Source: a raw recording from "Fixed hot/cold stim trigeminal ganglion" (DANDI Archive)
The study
Larval zebrafish with a nuclear calcium indicator in their neurons are imaged by two-photon microscopy while flowing water is warmed and cooled in a fixed sequence, to ask how neurons respond to hot and cold. The target is the trigeminal ganglion, which holds the head's somatosensory neurons.

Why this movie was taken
It is one of many recordings, several planes per fish, each with its own run; it was not chosen for what it shows. Fish 48, 6 days old, nac -/-; Elavl3-H2B:GCaMP6s, plane index 3. Neuronal nuclei brighten as calcium rises. The field may include neighbouring brain and ganglia; no structure is labelled. 'vglut' in the file name may mean an unlisted second label. Single panel, 0.434 µm pixels (about 167 µm wide), orientation uncertain. 198 frames, 0-1073 s, each averaging 5.4 s, so brief events are blurred. No motion or bleaching correction; sideways or depth shifts can mimic activity. Water: 24.8 °C at 0 s, 19.4 at 81 s, about 25 at 107-138 s, 30.4 at 164 s, 29.0 at 197 s, 33.8 at 227 s, about 32 at 258-320 s, 19.3 at 416 s, 18.3 at 500 s, about 25 at 548-629 s, 32.1 at 665-733 s, 25.5 at 812 s, 24.4 at 870 s, 19.0 at 923 s, 18.3 at 972 s, 28.6 at 1024 s, 25.8 at 1054 s, 31.2 at 1073 s.

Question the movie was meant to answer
Do nuclei in this plane change brightness with water temperature, which ones, and when?

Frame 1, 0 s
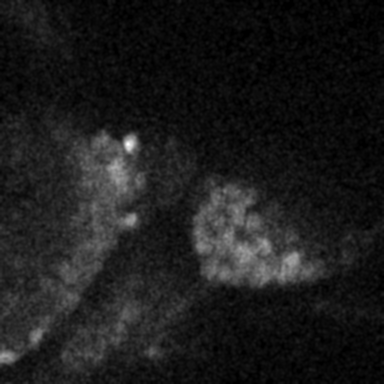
The compact, wedge-shaped cluster, about 70 µm long and 40 µm wide, is probably the trigeminal ganglion, a packed group of sensory neurons outside the brain. The long band of cells with a sharp border beside it is probably the edge of the brain, and the faint patch of nuclei near it could be another ganglion or out-of-focus tissue. Each trigeminal neuron sends one branch into the skin of the head and another into the hindbrain. In other zebrafish work, warming opens channels such as TRPV1 in some of these neurons, and separate groups raise or lower their activity with heat; how cold is encoded is less settled. Firing admits calcium, which reaches the nucleus, where H2B:GCaMP6s reports it with a short delay and a decay of roughly 2-4 s (PMC7694941, PMC8154985). A brief burst can therefore be nearly over within one or two frames, while a signal that lasts longer needs continued firing. The coming cooling and warming will test which cells follow temperature.

At 24.8 °C, the ganglion is in its starting state: most nuclei have similar, moderate signal, with brighter ones toward its tapered end. A few cells along the brain border are much brighter, one strikingly so. They could be active, could express more indicator, or could carry the possible second label. One frame cannot separate these, so this serves as the baseline for each nucleus.

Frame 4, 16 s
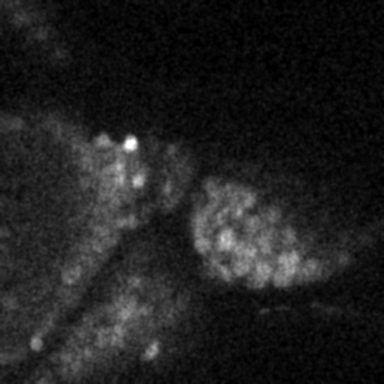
The fish's head has probably settled slightly in depth, so the plane now cuts a different layer of neurons; this is not convincing evidence of a temperature response. Nuclei change together in tissues with no shared reason to fire: one bright cell on the brain border fades while another emerges just above it, nuclei appear in the gap between brain and ganglion, and the patch beside the brain resolves into grainy nuclei. A thin strand also comes into view beside the ganglion. Most of this happens by 11 s, and the change then slows.

Within the ganglion, one central nucleus brightens steadily and stands out by 16 s. It could be a neuron whose calcium is rising as cooling begins, but a nucleus moving into focus would look the same. The very bright border cell stays bright throughout. The 0 s frame is therefore a poor baseline for individual nuclei; later frames, once the plane is steady, will serve better.

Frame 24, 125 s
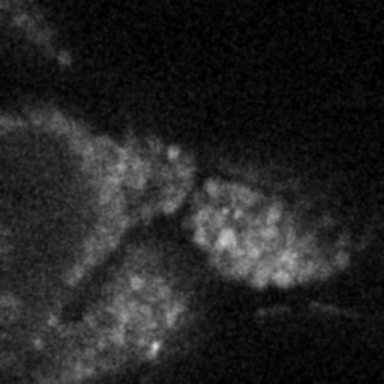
Individual cells at the brain border, rather than the ganglion as a whole, give the clearest activity during cooling. One border neuron is inconspicuous at 33 s, extremely bright at 54 and 71 s, then nearly back to its surroundings by 87 s, while neighbouring tissue barely changes. That is probably a calcium transient from sustained or repeated firing. A neuron where the brain meets the gap cluster also flares at about 76 s, near 20 °C, and again around 98-108 s, and a gap-cluster neuron is raised from about 65 to 87 s. These overlap the cooling, but one occurrence cannot separate a cold response from spontaneous activity. The very bright border cell fades between 54 and 87 s, leaving a faint nucleus in place, so calcium now explains it better than a fixed second label; it was bright before cooling began.

The ganglion shows no clear collective cold response, and its central nucleus stays bright through cooling and rewarming, which argues against a cooling-locked signal. The tissue itself slides about 2.5 µm as the water cools and most of the way back on rewarming, trailing the water by 10-20 s, and nuclei come and go with it by 125 s. The movement is therefore tied to temperature, probably through thermal expansion of the mount or specimen, so changes that accompany it cannot be credited to sensory activity alone.

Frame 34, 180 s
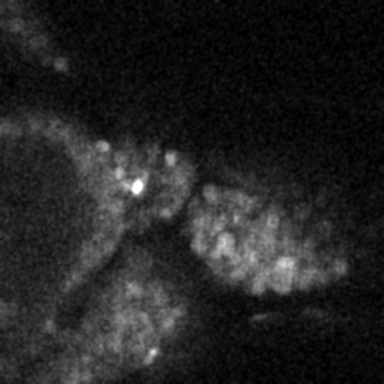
Warming draws a first brief, shared response from the trigeminal ganglion. At 158 s, near 29 °C, one mid-ganglion nucleus flares and about five others, mostly toward the tapered end, brighten modestly with it; nearly all have faded by 163 s. With an indicator decay of a few seconds, one short burst would do this. At 169 s a nucleus near the tapered end steps up and then holds its signal to 180 s, near 30.5 °C, which makes it a sustained heat candidate. Heat-gated channels in skin endings could drive both, although the tissue starts to slide with the warming after 158 s, so focus may contribute to the slower rise. The central nucleus stays prominent without a lasting rise.

At the brain border, the strongest heat candidate lies where the two tissues meet: inconspicuous at 142 s, its nucleus is bright by 153 s and brighter still at 169-180 s, as water rises from about 25 °C to about 30 °C. Continued firing would hold its calcium up this way. It also flared at 76 s in cold water, however, so heat is not its only drive. A neuron on the brain's outer edge peaks at 153 s but then dims, and a third, in the gap cluster, flares at 136 s, before the warming, so such transients also occur without heat. The next warming steps will test whether these responses repeat.

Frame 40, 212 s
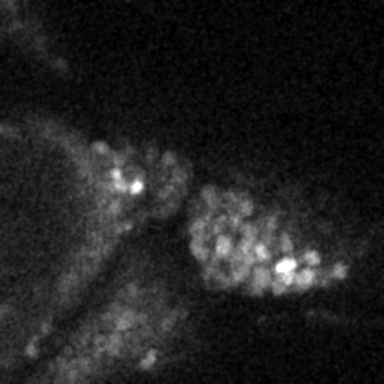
A group of trigeminal neurons from mid-ganglion to the tapered end fires together during strong warming. Between 207 and 212 s the heat candidate near the tapered end becomes the ganglion's brightest nucleus, and several neighbours brighten with it, as does the mid-ganglion nucleus that flared at 158 s. The water is climbing from 29.0 °C at 197 s to about 32 °C, so heat-gated channels in their skin endings may be driving firing that raises nuclear calcium. The heat candidate was already raised near 30 °C; it peaked around 185 s, eased as the water dipped toward 29 °C and rose again with it, as a neuron graded with temperature would. The others changed little between 163 and 207 s, which suggests that they need stronger heat or a rapid rise.

The tissue keeps sliding with the warming, the brain edge blurs and the gap cluster dims. However, the central nucleus barely changes and the pattern of quiet ganglion nuclei at 212 s still matches the preceding frame, so a depth shift is unlikely to have produced the jump. The next frames should show whether it persists.

The junction neuron stays bright through the small dip in temperature, and a neighbour beside it gains signal, so neither follows temperature closely.

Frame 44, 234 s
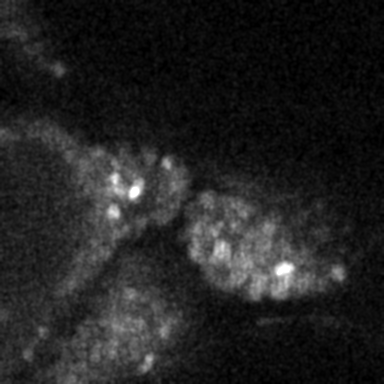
One trigeminal neuron near the tapered end sustains its heat response, while the wider group seen at 212 s fires only briefly. The sustained neuron's nucleus stays the ganglion's brightest through the 33.8 °C peak at 227 s and to 234 s, far longer than the indicator's decay of a few seconds, so it must keep firing. Its neighbours, including the one nearer the middle, lose most of their signal by 218 s while the water is still warming, and several brighten again, more weakly, at 223 s before fading. Short bursts would produce this, because H2B:GCaMP6s can lose most of a brief signal within one 5.4 s frame. Quiet nuclei also change at 218 s as the thin strand returns, so a shift in depth may sharpen that loss, but it does not readily explain a second rise. Some neurons may therefore signal the level of heat and others its rise.

At the brain border, a neuron just below the junction cells emerges by 218 s and strengthens to about 229 s, and one at the gap cluster's outer edge brightens more gradually. Both could be recruited by stronger heat, though the tissue's temperature-linked drift may contribute. The junction neuron stays bright, and the ganglion's central nucleus stays prominent without a clear rise.

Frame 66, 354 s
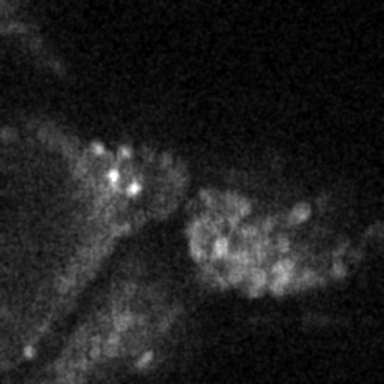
The trigeminal neuron near the tapered end now has the best case for heat sensitivity. Its nucleus stays bright through the roughly 32 °C plateau, with some waver near 305 s, then dims from about 321 s and nearly matches its neighbours by 354 s, after the plateau ends and as the water heads toward 19.3 °C at 416 s. The decline takes about 30 s, much longer than the indicator's own decay, so it probably follows firing that eases as heat-gated drive falls. The tissue has moved little by 332 s, so lost focus cannot explain the start of the fade.

The wider group also fires again within steady heat: at 310-316 s the mid-ganglion nucleus flares and several nuclei toward the tip brighten with it, then drop by 321 s, while the quiet nuclei around them do not change. Rising temperature is therefore not required.

At the brain border, the neuron below the junction has faded by 256 s while the water is still hot, so its signal was transient. The junction pair stays bright into the cooling, and two neurons on the outer edge gain signal, one flaring at 316 s. By 354 s a nucleus stands out on the ganglion's outer flank. It could be an early cooling response, but nuclei emerging beyond the tip show that the depth is also changing.

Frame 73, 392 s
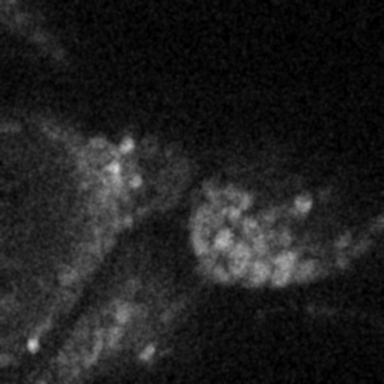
The junction neurons at the brain border lose their sustained calcium signal during cooling, while one nucleus on the trigeminal ganglion's outer flank stays active through it. The junction neuron nearer the brain stays bright to 370 s and is clearly dimmer by 381 s; its partner on the gap-cluster side is still bright at 381 s, then fades by 392 s. The stagger favours separate declines in firing, perhaps as heat-related drive ends. By 387-392 s the gap cluster also fades and ganglion nuclei sharpen as the tissue slides with the cooling, so changing depth may exaggerate the later loss.

The outer-flank nucleus is bright from 354 s and, despite a dip at 381-387 s, is still well above its surroundings at 392 s, while the water falls from about 28 °C to 22.6 °C. Over half a minute of raised signal means repeated firing if the nucleus is in focus throughout, which makes it a tentative cooling candidate. Nuclei beyond the tip came into view with it, so depth remains an alternative. The ganglion shows no collective cold response: the heat candidate does not recover, and the central nucleus stays prominent, softening slightly at 392 s. A border neuron at the far end of the brain edge brightens toward 392 s, a tentative cold candidate to follow as the water reaches 19.3 °C at 416 s.

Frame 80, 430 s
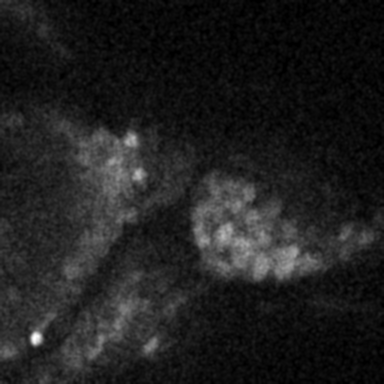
A border neuron fires strongly as the water nears its cold level, but only briefly. Its nucleus is inconspicuous at 398 s, brilliant at 403 s, much dimmer at 414 s and lost among its neighbours by 425 s, while the water stays cold. This resembles the border transient during the first cooling, and could mark a response to falling temperature or spontaneous firing. A burst followed by indicator decay over several seconds can account for the fade.

The nucleus on the ganglion's outer flank is still bright at 398 s, about half as bright at 403 s, and nearly gone by 409-414 s, as the water reaches about 20 °C and stops falling fast. That would fit a neuron driven by cooling rather than by cold. The fish does shift around 403 s, when nuclei briefly emerge in the gap and beyond the ganglion's edge, so lost focus may contribute; nuclei beyond the tip nevertheless stay in view after the flank nucleus has gone.

The far-end border neuron dips at 398-403 s, then recovers and is brightest at 430 s, which keeps it a tentative cold candidate; only rewarming can test it. The trigeminal ganglion still shows no collective cold response, and its central nucleus becomes somewhat less prominent from 419 s, with no sign of cold-driven firing.

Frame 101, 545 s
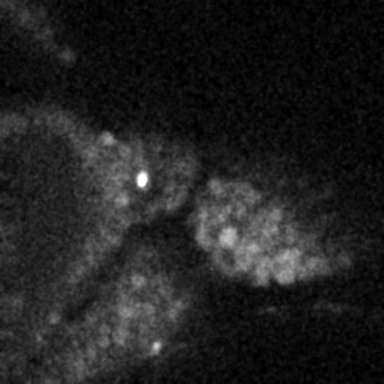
The border neuron at the far end of the brain edge now makes the best case for cold sensitivity. Its nucleus stays bright, with a dip around 468-490 s, through the 18-19 °C period until 507 s, then falls stepwise at 512 and 517 s and nearly vanishes by 523 s as rewarming from 18.3 °C begins. Firing maintained by cold and released by warming would fit, and the indicator's decay of a few seconds is fast enough to follow it. The tissue has barely moved by 517 s; its larger slide, when the gap cluster and the patch beside the brain resolve, comes later, by 545 s. Lost focus is therefore a poor explanation for the fade. The final cooling should test it.

Two other cells do not track temperature. The junction neuron on the gap-cluster side is bright at 468 and 507 s, dim at 447 and 523 s, and most intense at 545 s near 25 °C, while a neuron within the gap cluster peaks at about 458-468 s and again at 523 s. Repeated bursts would explain both. The junction neuron on the brain side, so bright in the heat, stays dark throughout.

The ganglion gives no collective response to cold or rewarming, though this rewarming stops at 25 °C. Its central nucleus regains prominence from 490 s without following either.

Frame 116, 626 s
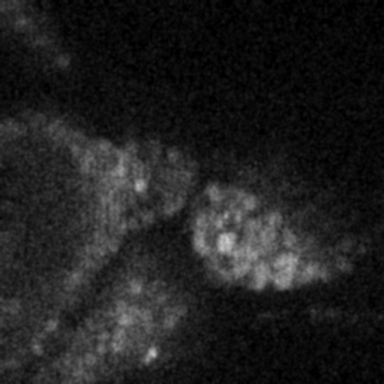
Spontaneous firing at the brain border dominates while the water holds near 25 °C, so these bursts need no temperature change. The gap-side junction neuron is intense at 545-567 s, weaker by 577 s, strong at 583-588 s, dim at 599 s, brilliant again at 610 s and dim at 626 s. It occupies the same place as the junction neuron that stayed bright through heating, so its link to heat is weaker. Each fall takes a few frames, as H2B:GCaMP6s would show between bursts. Its brain-side partner, in contrast, remains weak. A gap-cluster neuron flares at 572 s, and one below the junction stands out briefly at 556 s. The tissue drifts back only slowly here, so firing explains these bursts better than focus, although the outer-edge neuron's loss by 588 s could be either.

The trigeminal ganglion stays quiet as a group, and its central nucleus remains prominent at steady temperature, consistent with a high baseline or stronger indicator expression. The far end of the brain edge shows only a modest signal near 604-620 s, well below its cold level, which fits the cold candidate without confirming it.

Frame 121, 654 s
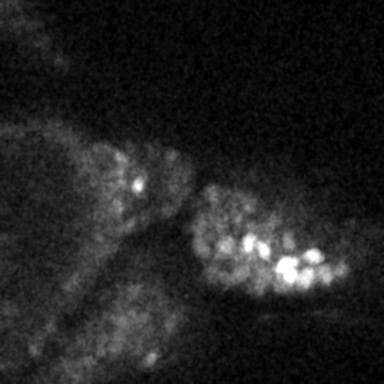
A subset of trigeminal neurons has fired almost together during warming, the ganglion's strongest response so far. The heat candidate near the tapered end starts brightening at 648 s, at about 29 °C; by 654 s about eight nuclei, from mid-ganglion to the tip, have brightened, several of them intensely. They include the mid-ganglion and tip nuclei that fired together at 158, 212 and 316 s. The water is rising from about 25 °C at 629 s toward 32.1 °C at 665 s, so heat-gated channels in their skin endings probably reached threshold, perhaps helped by the rate of warming. The central nucleus and many others do not rise, which points to a specialised subset.

The head also moved during this frame: quiet nuclei look different at 654 s from the frame before. That fits a struggle, which could be an escape from heat or could itself recruit touch-sensitive trigeminal neurons. Movement alone cannot easily explain such a large, selective jump, and the earlier group responses came with the quiet nuclei in place.

At the brain border, the gap-side junction neuron flares at 632 s, dims, and is bright again by 648-654 s, while an outer-edge neuron peaks at 637 s and fades, so neither matches the ganglion's timing.

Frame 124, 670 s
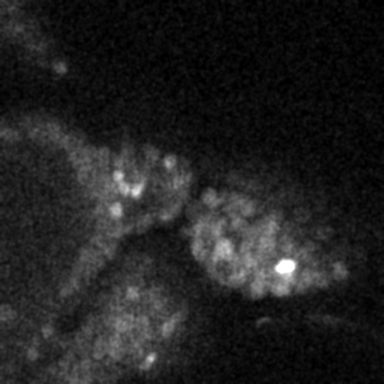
The ganglion's near-synchronous response collapses to one strongly active trigeminal neuron as the water reaches 32.1 °C at about 665 s. Most of the group is near background by 659 s, leaving two adjacent nuclei. The lower one fades through 664 s and nearly matches its neighbours by 670 s; the upper one dips at 659 s, then becomes the ganglion's brightest nucleus. It is the earlier heat candidate, still firing as its heat-gated drive persists, while the others fire only briefly.

Losing most of the group's signal within one or two frames is compatible with a short burst, because H2B:GCaMP6s decays in a few seconds, and the same happened at 316 s without any movement. The quiet nuclei return by 659 s to much the same pattern as before the volley, so the head's movement at 654 s was brief. A struggle, perhaps heat-evoked, therefore accompanied this volley, and touch neurons could have contributed to it.

At the brain border, several nuclei join the gap-side junction neuron by 670 s. They could be recruited by heat, but nuclei sharpening in the patch and beyond suggest that the tissue's slide with warming contributes.

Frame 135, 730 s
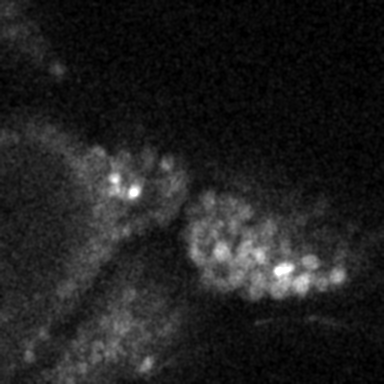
One trigeminal neuron near the tapered end keeps firing through the roughly 32 °C plateau: its nucleus remains the ganglion's brightest throughout, perhaps slightly weaker late on. This strengthens it as the sustained heat candidate. The neuron directly below it regains signal from 675 s, stays raised past 700 s, then fades, so its activity is more intermittent.

The wider group fires twice more at steady heat. Several tip nuclei brighten at 692-697 s and are faint again by 702 s; at 730 s they reappear together with one or two in mid-ganglion. The tissue has settled by then, and at 730 s the quiet nuclei match those in the frame before, so a changing depth does not explain this volley; the match is slightly poorer around 692-702 s. The neurons that fired together at 316 and 654 s are therefore probably giving repeated short bursts while the water stays hot. Rising temperature is not required, although these bursts could accompany brief struggles that leave no lasting displacement.

At the brain border, two junction neurons stay bright, the gap-side one strongest, consistent with heat drive but not proof given earlier spontaneous bursts; an outer-edge neuron flares only at 708 s.

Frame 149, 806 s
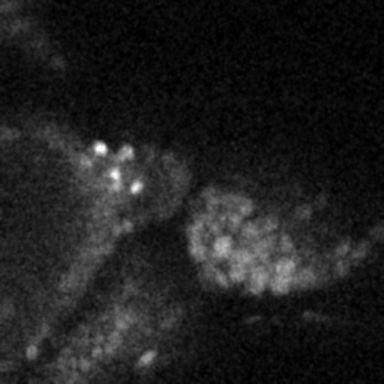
The sustained heat candidate in the trigeminal ganglion switches off again as the water cools, repeating what it did after the first plateau. Its nucleus drops noticeably at 735 s, is still the brightest near the tapered end at 741 s, weaker by 757 s, and close to its neighbours by about 784 s, while the central nucleus keeps its signal. The tissue stays almost still until about 757 s, so most of this fade happens in an unchanged plane. It also takes much longer than the indicator's decay, so firing itself is probably declining as heat-gated drive eases; the repeat makes this the best temperature-linked cell here. The tip and mid-ganglion neurons mostly lose their signal by 735 s, with the quiet nuclei unchanged, as the end of a short burst would look.

The brain border stays active without strong heat. The brain-side junction neuron remains bright and its gap-side partner weakens only partly. One outer-edge neuron flares at 768 s and again at 806 s, and its neighbour stays raised from 779 s. A brain-side cell flares at 790-795 s and is nearly dark by 801 s; it is the cell that flared at 403 s, also in falling temperature. These staggered bursts suggest spontaneous firing, though cooling could recruit some.

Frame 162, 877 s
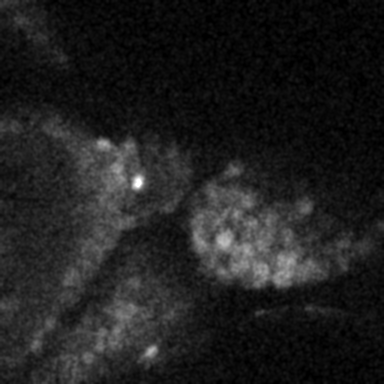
Activity at the brain border narrows to one repeatedly firing neuron while the water holds near 25 °C. The gap-side junction neuron is bright at 817 s, dimmer at 828 s, bright again at 839-855 s, faint at 866 s and brilliant at 877 s, so it probably fires in spontaneous bursts, which weakens the heat link I suggested for it at 730 s. Its brain-side partner declines more gradually and is nearly lost in the surrounding tissue by 877 s. That takes about a minute, far longer than the indicator's decay, so its firing probably wanes after the heat, as it did after the first hot period. The outer-edge neuron has lost most of its flare by 817 s.

The trigeminal ganglion stays quiet: the heat candidate remains close to its neighbours and the central nucleus holds its signal. By 871-877 s the outer-flank nucleus that was bright in the previous cooling shows weakly again, and another appears farther along. A slow change in depth could bring them into view, so this is only a hint of early cooling activity. The far-end cold candidate is weak apart from a small rise near 849 s, a useful baseline for the final cooling.

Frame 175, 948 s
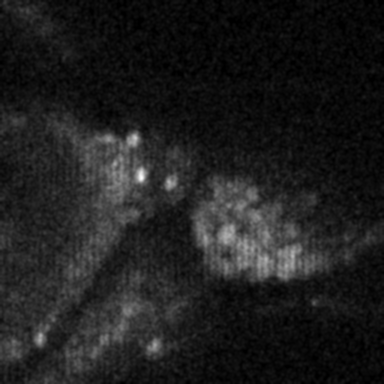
The far-end neuron at the brain border responds again as the water cools, which strengthens it as the cold candidate. Its nucleus is weak at 877-915 s, stands out by 926 s, when the water is near 19 °C, and strengthens through 948 s. A steady rise in the cold fits sustained firing, and it repeats what this cell did in the previous cold period. A nucleus just inside the brain beside it also gains signal by 937-948 s, and the tissue again slides with the cooling, so depth could contribute; rewarming will be the next test.

One nucleus on the trigeminal ganglion's outer flank responds to this cooling too. It brightens from about 893 s, peaks at 915 s while the water is falling through 20 °C, and fades by 937 s once the water stays near 19 °C. It is the same nucleus that was bright from 354 to 398 s during the previous long cooling and dimmed as the water reached its cold level. This pattern fits a neuron signalling falling temperature, although the first, faster cooling did not show it and focus may limit when it can be seen. The ganglion gives no collective cold response.

Other neurons fire in bursts. The gap-side junction neuron fades by 888 s and flares again at 937-948 s, a gap-cluster neuron peaks at 899 and 948 s, and an outer-edge neuron stays raised from about 904 s. Striping at 948 s makes fine differences within the ganglion unreliable.

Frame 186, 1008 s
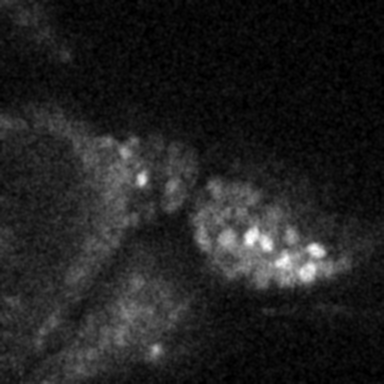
A subset of trigeminal neurons fires together again during warming, repeating the 654 s pattern. The ganglion is quiet through 997 s; by 1008 s five nuclei from mid-ganglion to the tip are intense, while the central nucleus and most others do not rise. Water is climbing at up to 0.35 °C per second and has reached about 28 °C at 1008 s. Earlier group responses began at about 29 °C or above, so this volley comes slightly cooler, which may reflect the fast ramp. The rewarming after 500 s stopped at 25 °C, so its silence does not argue against a warm threshold. The head moves about 1 µm in this one frame, and the tip and gap cluster shift and sharpen, so a struggle or touch input remains possible.

The far-end border neuron stays bright to 975 s, dims from 980 to 986 s and is nearly lost by 997 s. The tissue scarcely moves until 991 s, so this second loss on rewarming is not explained by the 1008 s shift and makes it the strongest cold candidate. The gap-side junction neuron fades by 986 s and recovers by 1002 s, and an outer-edge neuron peaks at 986-997 s, so border bursting continues separately.

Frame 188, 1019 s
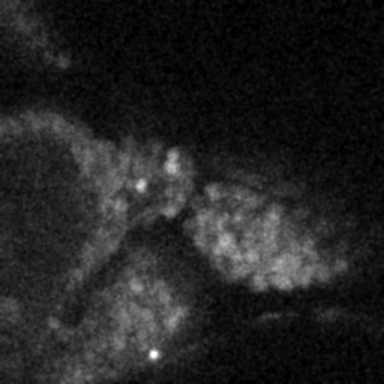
The trigeminal group's calcium signal disappears within about 11 s, through the end of a short burst, through the neurons leaving the imaged plane, or both. The five nuclei are clearly dimmer at 1013 s, and none stands out by 1019 s, although the water is still warming toward 28.6 °C at 1024 s. H2B:GCaMP6s decays in a few seconds, and at 316 and 730 s the same group faded as fast with the quiet nuclei unchanged, so falling calcium alone could do this. This time, however, the ganglion's outline and nuclear pattern change progressively, the thin strand sharpens and the patch beside the brain resolves into nuclei, so the depth is shifting too. The volley's end therefore cannot be timed. The abrupt movement at 654 and 1008 s fits a struggle, perhaps triggered by warming, but the volleys without movement show that a visible struggle is not required.

Two gap-cluster nuclei brighten by 1019 s, through firing or refocusing. The gap-side junction neuron dips at 1013 s and recovers. A compact spot beside the patch, smaller than ganglion nuclei, sharpens with the shift, so it is weak evidence of heat-driven activity.

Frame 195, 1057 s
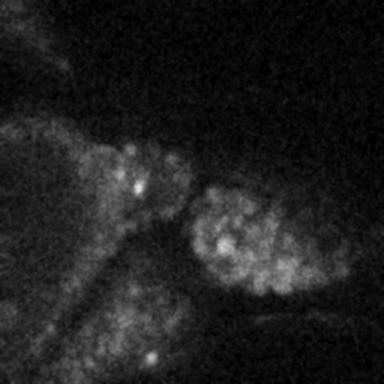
The trigeminal ganglion settles back to quiet while the water slips from 28.6 °C at 1024 s to 25.8 °C at 1054 s. No volley recurs, and the tip shows only modest, unsynchronised signal. The central nucleus stands out more by 1046-1051 s, but the patch beside the brain blurs and the ganglion's near end sharpens over the same period, so the plane is probably drifting back rather than that neuron firing more. The compact spot beside the patch also softens and dims, which fits lost focus better than falling heat drive.

The gap-side junction neuron is bright at 1024 s, almost gone at 1029 s, brilliant at 1035 s, dim at 1051 s and bright again at 1057 s. Repeated bursts can produce this, because H2B:GCaMP6s loses most of a brief signal within about 5 s, and the neighbouring tissue looks unchanged across the 1024-1035 s dip. Small movements of a compact nucleus could sharpen the steps but are not needed. One gap-cluster nucleus fades by 1024 s and its neighbour more slowly, while a brain-side nucleus emerges by 1051 s, through firing or refocusing.

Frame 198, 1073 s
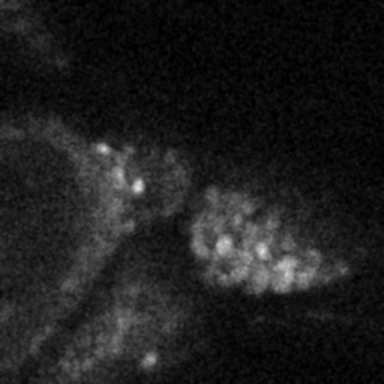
The trigeminal warm-responsive group probably starts to fire again as the water warms from 25.8 °C at 1054 s to 31.2 °C at 1073 s. One mid-ganglion nucleus is barely distinct at 1068 s and intense at 1073 s; it is the nucleus that led the brief response at 158 s and fired with the group afterwards. Several nuclei toward the tip, and the sustained heat candidate among them, rise modestly in the same frame, while the central nucleus changes little. Heat-gated channels in their skin endings could drive this. No volley as strong as those at 654 and 1008 s appears, but the recording ends just as the water passes 30 °C. In the first warming the heat candidate took until 169 s, about 5 s after the water passed 30 °C, to step up, so its small rise here does not count against it.

An outer-edge border neuron brightens progressively from 1062 s, perhaps with warming, although it may be one that also burst without heat. The gap-side junction neuron nearly vanishes at 1068 s and returns at 1073 s, as between its earlier bursts. The patch and thin strand also blur, so continuing drift in depth may exaggerate the new signals.

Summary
Trigeminal neurons carry temperature and touch signals from the head skin to the hindbrain; their firing raises nuclear calcium, which H2B:GCaMP6s reports with a decay of about 2-4 s (PMC7694941, PMC8154985). In this plane, most neurons of the probable ganglion showed no clear temperature response. One neuron near the tapered end rose near 30 °C (169 s), stayed bright through both plateaus near 32 °C (about 207-332 s and 648-757 s) and faded on cooling, as sustained heat-driven firing would predict. A subset from mid-ganglion to the tip fired together briefly at 158, 212, 316, 654, 692-697, 730 and 1008 s, and weakly at 1073 s, always in water of about 28 °C or more. One flank nucleus was bright during both long coolings (354-398 s and 893-931 s).

At the brain border, a far-end neuron was bright in the second and third cold periods (about 392-512 s and 926-980 s) and faded on each rewarming. The brain-side junction neuron stayed bright through both long hot periods and faded slowly afterwards. Its gap-side partner and the outer-edge neurons burst at all temperatures.

The whole tissue slid sideways by about 8 µm with water temperature, trailing it by roughly 20 s, and depth changed with it. Focus was therefore itself locked to the stimulus.

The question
The movie answers this partly. A few nuclei change with temperature; most do not. The best heat candidate is the neuron near the ganglion's tapered end: brightest at 234 s (near 33.8 °C), close to its neighbours at 626 and 877 s (near 25 °C). Its second fade began while the tissue was still, so focus alone does not explain it. The brief group responses are warm-associated, on ramps (158, 212, 654, 1008 s) and at steady heat (316, 697, 730 s). The head moved abruptly at 654 and 1008 s, but quiet nuclei stayed in place at 316 and 730 s, so depth shifts did not create those volleys. The best cold candidate is the far-end border neuron, which probably lies outside the ganglion; both its losses on rewarming came before the tissue moved much. Within the ganglion, the flank nucleus is a tentative cooling candidate, and no collective cold response appears. Temperature-locked drift prevents firm cell counts, and 5.4 s frames prevent exact response times.

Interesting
First, the same trigeminal subset gives repeated short volleys only in warm water in this plane, even at constant temperature. They may be warm-sensitive neurons firing in bursts, or touch neurons driven by heat-evoked struggles. Other recordings of this fish, in separate runs, show similar volleys at about 157, 212, 653 and 1013 s, but two also show them in cooling water (about 76 and 415 s). Confidence is moderate for the warm association, low for its cause. Tail tracking, varied ramps and a paralysed fish would separate these.

Second, sustained and brief heat activity come from different trigeminal neurons, one perhaps signalling the level of heat and the others intermittent events. Confidence is moderate for the difference in time course, low for what each encodes. Repeated steps and long plateaus in motion-corrected volumes, plus TRPV1 labelling or loss, would test it.

Third, the flank nucleus was bright only while water fell slowly, and the far-end border neuron while it stayed cold, so cooling and cold may be carried by different cells. Confidence is low for the flank nucleus, since it may be in focus only at some depths and the first cooling did not show it, and moderate for the border neuron's repeated association. Randomised cooling with drift-corrected volumes, atlas registration and trigeminal ablation would show whether both are real and whether the border cell needs trigeminal input.

